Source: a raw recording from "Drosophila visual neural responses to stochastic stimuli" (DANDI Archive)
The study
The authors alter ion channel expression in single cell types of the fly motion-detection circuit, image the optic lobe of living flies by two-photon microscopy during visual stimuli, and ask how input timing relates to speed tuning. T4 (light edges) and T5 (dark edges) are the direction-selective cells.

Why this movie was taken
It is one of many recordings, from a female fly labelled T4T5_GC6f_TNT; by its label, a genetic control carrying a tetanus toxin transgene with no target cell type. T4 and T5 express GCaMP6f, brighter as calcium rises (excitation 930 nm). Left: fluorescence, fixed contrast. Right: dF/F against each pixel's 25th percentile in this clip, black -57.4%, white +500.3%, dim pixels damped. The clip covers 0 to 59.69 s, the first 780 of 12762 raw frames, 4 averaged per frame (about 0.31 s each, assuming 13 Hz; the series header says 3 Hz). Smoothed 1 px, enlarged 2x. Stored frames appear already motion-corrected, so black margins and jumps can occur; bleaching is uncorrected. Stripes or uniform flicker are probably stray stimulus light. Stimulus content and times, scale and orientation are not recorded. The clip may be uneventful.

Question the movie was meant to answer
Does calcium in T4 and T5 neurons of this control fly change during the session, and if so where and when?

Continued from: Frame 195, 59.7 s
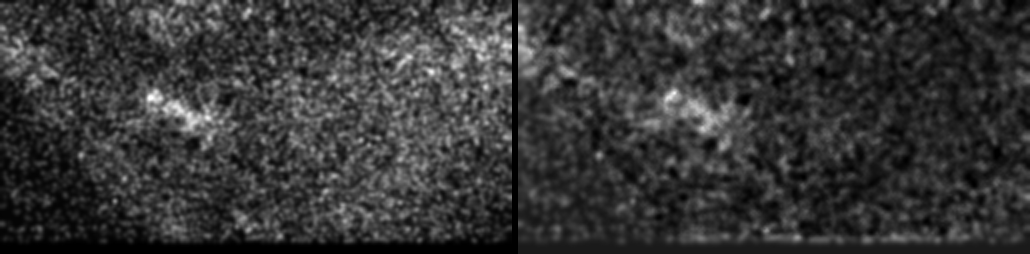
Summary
T4 and T5 compare inputs offset in space and time; from other work, motion in the preferred direction depolarises them and admits calcium, which GCaMP6f reports. With no target cell type for tetanus toxin, the circuit should transmit normally. Here local groups brighten in place between quiet periods (about 5 to 7, 28.6 to 32.3 and 53.8 to 56.9 s). A bundle between margin and band rises strongly at 8.3 to 12, 33.5 to 37 and 57.5 s to the end, each time from the end nearer the margin toward the deeper end. Upper-arm clusters follow near 12.3 and 36.6 s, with another rise at 16.3 s. The forked band brightens near 0.6 and 23.7 to 26.5 s, and the upper arm alone near 48 s. The fixed spot, margin and resting outlines remain, so a change of depth is not the main explanation. Small movements mostly alter sharpness between frames. Stray stimulus light fills the field in slow waves, high at about 12 to 22 and 37 to 45 s, and lifts dF/F even outside the tissue.

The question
Most likely yes. The largest changes are in the bundle, peaking near 9.8 s, 35.1 to 35.7 s and 59.1 s; 10.2 s shows it well, and 5 and 30 s show it at rest. Its first and third peaks exceed tenfold its resting contrast with nearby tissue, and the second is about half as large. The upper arm changes by about 1.3 to 2 times. Each bundle rise accompanies increasing stray light and ends while that light is still high or rising, so the cells do not simply follow brightness. Other flies show the same timing of stray light, and one control of this genotype shows brief local signals near 9, 33 and 59 s, supporting visual timing. Stimulus content is unknown, and a smaller stimulus-linked movement cannot be excluded without a calcium-insensitive marker. No sustained population-wide response is seen; a broad transient occurs only in the first two seconds.

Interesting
1. Stray light repeats about every 24.3 s, and the bundle responds on each rise. The upper arm is raised during both falls, near 24 and 48 s, and the lower arm during the first only. This may separate light-driven and dark-driven groups, perhaps T4 and T5, but layers are unknown and motion may change with the light. Confidence is high for the bundle's timing, low for the cell types. Align with the stimulus log and present light and dark edges separately.

2. In all three events the bundle's deeper half lags the end near the margin by roughly a quarter to half a second. A visual edge crossing a retinotopic map could do this; different input delays could too. Confidence is moderate for the order, low for its cause. Reverse the stimulus direction and see whether the order reverses.

3. Nearly the same upper-arm cluster follows the bundle's peak by about one to three seconds near 12 and 36 s. I now think sequential activity is likelier than a repeated path through depth. Confidence is moderate with two cycles. Receptive-field mapping with fast volumetric imaging would test it.

